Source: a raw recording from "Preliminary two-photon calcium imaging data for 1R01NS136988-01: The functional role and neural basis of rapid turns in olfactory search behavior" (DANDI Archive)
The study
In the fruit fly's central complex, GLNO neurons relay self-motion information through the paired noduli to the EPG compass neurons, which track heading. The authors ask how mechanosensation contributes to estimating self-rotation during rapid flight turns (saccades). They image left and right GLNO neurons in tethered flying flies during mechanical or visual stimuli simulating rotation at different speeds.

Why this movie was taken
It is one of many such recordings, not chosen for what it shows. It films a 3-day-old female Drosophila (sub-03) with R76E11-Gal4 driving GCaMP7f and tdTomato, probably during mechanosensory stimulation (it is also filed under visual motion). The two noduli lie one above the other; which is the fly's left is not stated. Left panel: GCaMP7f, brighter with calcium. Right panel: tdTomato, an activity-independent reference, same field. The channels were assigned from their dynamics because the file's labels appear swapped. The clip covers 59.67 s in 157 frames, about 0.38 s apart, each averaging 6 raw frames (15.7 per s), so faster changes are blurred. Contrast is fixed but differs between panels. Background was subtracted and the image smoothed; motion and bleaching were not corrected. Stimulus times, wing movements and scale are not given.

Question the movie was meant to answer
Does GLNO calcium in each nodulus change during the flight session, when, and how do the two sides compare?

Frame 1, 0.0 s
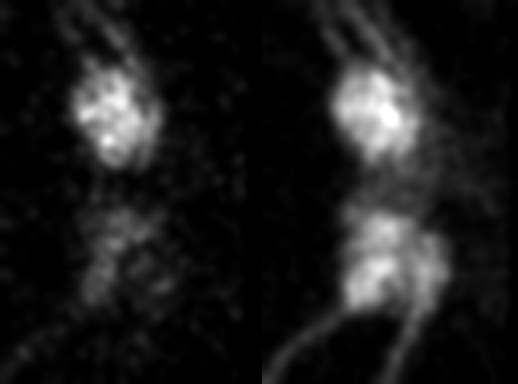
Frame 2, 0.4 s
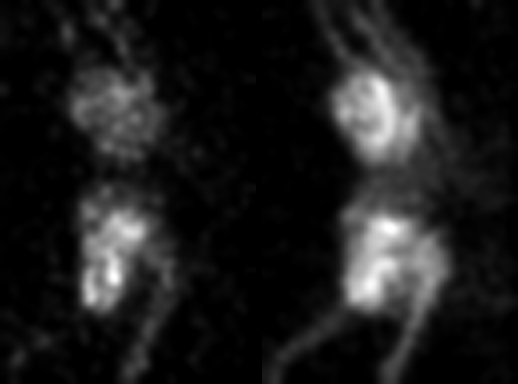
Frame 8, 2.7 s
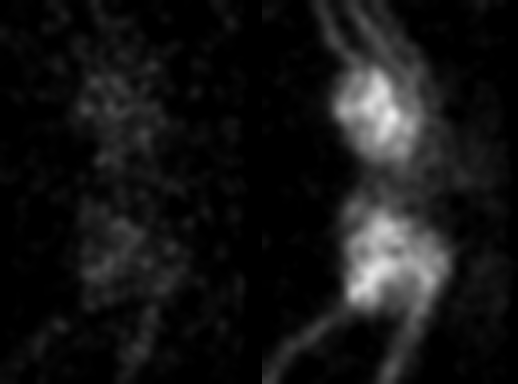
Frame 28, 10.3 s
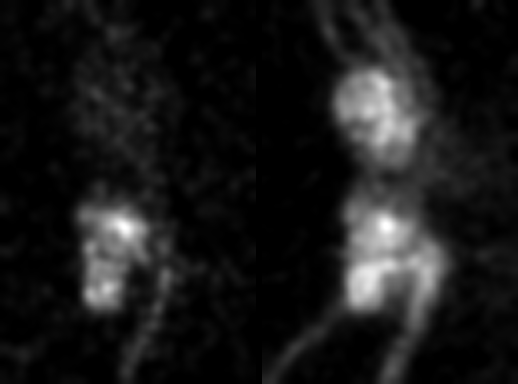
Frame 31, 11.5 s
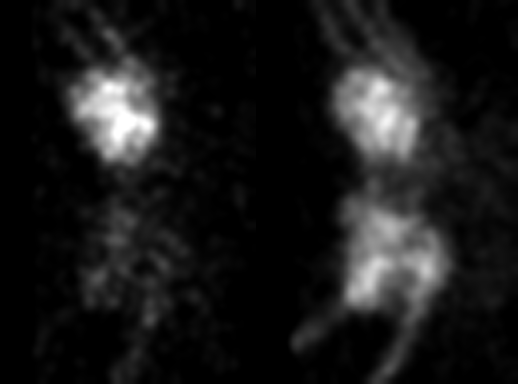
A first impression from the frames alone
GLNO calcium alternates strongly and irregularly between the two noduli. Seen: strong GCaMP7f is almost always in one nodulus at a time (upper at 0.0, 11.5, 16.8, 34.0, 42.5, 50.9 s; lower at 0.4, 10.3, 13.4, 23.7, 37.5, 45.9, 52.8 s), with bouts from under a second to several seconds. tdTomato stays bright on both sides, so focus, movement or bleaching cannot produce opposite swings. Established: GLNO cells provide input to PEN neurons in the connectome, and left-right PEN imbalance shifts the EPG bump. Inference: the left-right difference could act as a signed turn signal, driven by the stimulus or by the fly's own turning.

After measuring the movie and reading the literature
Fly turn-sensing inputs alternate between two sides
In recordings from tethered flying flies, calcium in nerve cells that feed the brain's compass rose on one side as it fell on the other, strongly in four of five flies and weakly in the fifth; this fits a left-versus-right turn signal already described for this circuit, but turning itself was not available to test.

The key test cannot be run: the files hold no stimulus or wing traces, so whether this signal reports turning is untested, and the interpretation stays "cannot tell". What can be tested is the alternation itself, and it is real.

GLNO neurons feed PEN neurons, which shift the fly's compass (PMC9477501). In the main movie, calcium in the two noduli is opposed at zero lag (r -0.69, beyond all 142 circular shifts; ratio r -0.69), and both are above half-maximum in 3 of 157 frames against 13.9% expected. Each side swings more than fourfold in bouts of 0.4-4.2 s. Neither is above half in 25% of frames, so "almost always one side" is too strong. Incoming fibres carry the same sign as their nodulus.

Opposition is strong in 5 of 6 movies and 4 of 5 flies (r -0.67 to -0.83). In sub-01 it is weak (r -0.24; ratio p 0.11), both sides are sometimes bright together, and further averaging does not restore it. Opposition is therefore common in these flies but not compulsory.

The data handling is unlikely to have made it. Extra averaging leaves r near -0.70. The background residual varies by 1.5 raw units, whereas about 55 would be needed. Motion is small. tdTomato does follow GCaMP on its own side and is itself opposed, against the reader's assumption of a flat reference, but by only 7%, mostly removed with the GCaMP-related term. No projection is described, and the excerpt covers 942 of 2342 raw frames, so the rest is unseen.

The best explanation, about 80%, is opposite tuning of left and right GLNO cells to rotation, from the stimulus, the fly's own steering or both. Repetition at about 12.6 s or twice that hints at stimulus locking in 2 of 3 visual movies after correction. The third fails, and none of the three mechanosensory movies shows it, nor is a shared sequence found.

The nearest paper I opened, PMC5440168, reports flip-flopping of PEN calcium between the noduli as walking flies turn. PMC11703117 credits a 2023 preprint, which I could not open, with GLNO rotational-velocity signals. What may be new is seeing the alternation in the GLNO line during flight and in mechanosensory recordings (strong in 2 of 3 flies). The record plans the comparison but reports no result.

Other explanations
A-C are sub-readings or alternatives whose shares are judgement, not measurement.

A. Stimulus drive alone (about 30%). For: suggestive periodicity in 2 of 3 visual movies. Against: no period in the main movie or 2 other mechanosensory movies, and cross-movie alignment does no better than time-reversed traces overall. A pseudo-random schedule would look the same, so it is not excluded.

B. The fly's own steering, or steering mixed with stimulus (about 50%, and together with A the 80% above). For: irregular 0.4-4.2 s bouts; GLNO said to rely mainly on motor signals. Against: no test possible, wing traces absent.

C. Intrinsic reciprocal inhibition that alternates without rotation (about 10%). For: near-exclusive states in 4 of 5 flies. Rises follow the other side's fall in 11 of 15 main-movie cases, but the median lag of 0.16 s is below the 0.38 s frame interval and the fraction is 46% of 26 in sub-01, so order is not evidence. Against: both-low periods up to 1.5 s in main and 2.7 s in sub-01, and both-high periods in sub-01.

D. Motion, focus, bleaching, crosstalk, background subtraction or averaging (under 3%). For: tdTomato is itself weakly opposed. Against: see artefact checks.

E. Non-GLNO cells in R76E11 contributing materially (about 7% as the main source). PMC6283239 images the LAL-gall-NO1 cell from this line, but these movies cannot exclude others.

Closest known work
Nearest paper opened: PMC5440168 (Turner-Evans 2017; selected passages). Same: calcium flip-flops between the noduli with turn direction, and the left-right difference correlates with angular velocity (R 0.65, 10 flies). Differs: PEN neurons, walking in darkness, turning measured. Left as new here: the same kind of alternation in GLNO-line fibres during tethered flight, in recordings labelled mechanosensory as well as visual, without measured turning.

PMC11703117 (locust model 2024; opened): states that fly GLNO neurons supply rotational velocity to PEN, mainly motor and conditionally visual, citing Hulse et al. bioRxiv 2023. That preprint is the likely closest prior result; a title search did not return it and I did not open it, so how much is left as new is uncertain.

PMC9477501 (connectome; opened): GLNO to PEN connection; anatomy only.

PMC10175609 (locust; opened): two mirror-symmetric CL2 cells respond oppositely to simulated yaw; other species and cell class.

PMC6283239 (opened): R76E11 image of the LAL-gall-NO1 cell; anatomy only.

PMC10705278 (opened, no GLNO match) and PMC7793622 (not opened): less close.

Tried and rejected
Fixed-period switching in the main movie: not found.

Periodicity in all three visual movies: narrowed. Uncorrected p 0.001, 0.0035, 0.02; only the first two survive correction for six movies. Switch times in the two sub-30 movies gave 3.15 s (p 0.02, 0.006), one fly and many periods, not used.

A common stimulus sequence across movies: not supported; of 15 pairs, most do not beat the time-reversed control clearly.

ROI error as the cause of weak opposition in sub-01: rejected, two coherent blocks with a boundary near y=190.

Averaging as the cause of the opposition: rejected for bins of 0.38-1.53 s. Background subtraction as the cause: rejected.

Fall-before-rise order as evidence of inhibition: rejected, below the frame interval, asymmetric GCaMP kinetics, and absent in sub-01.

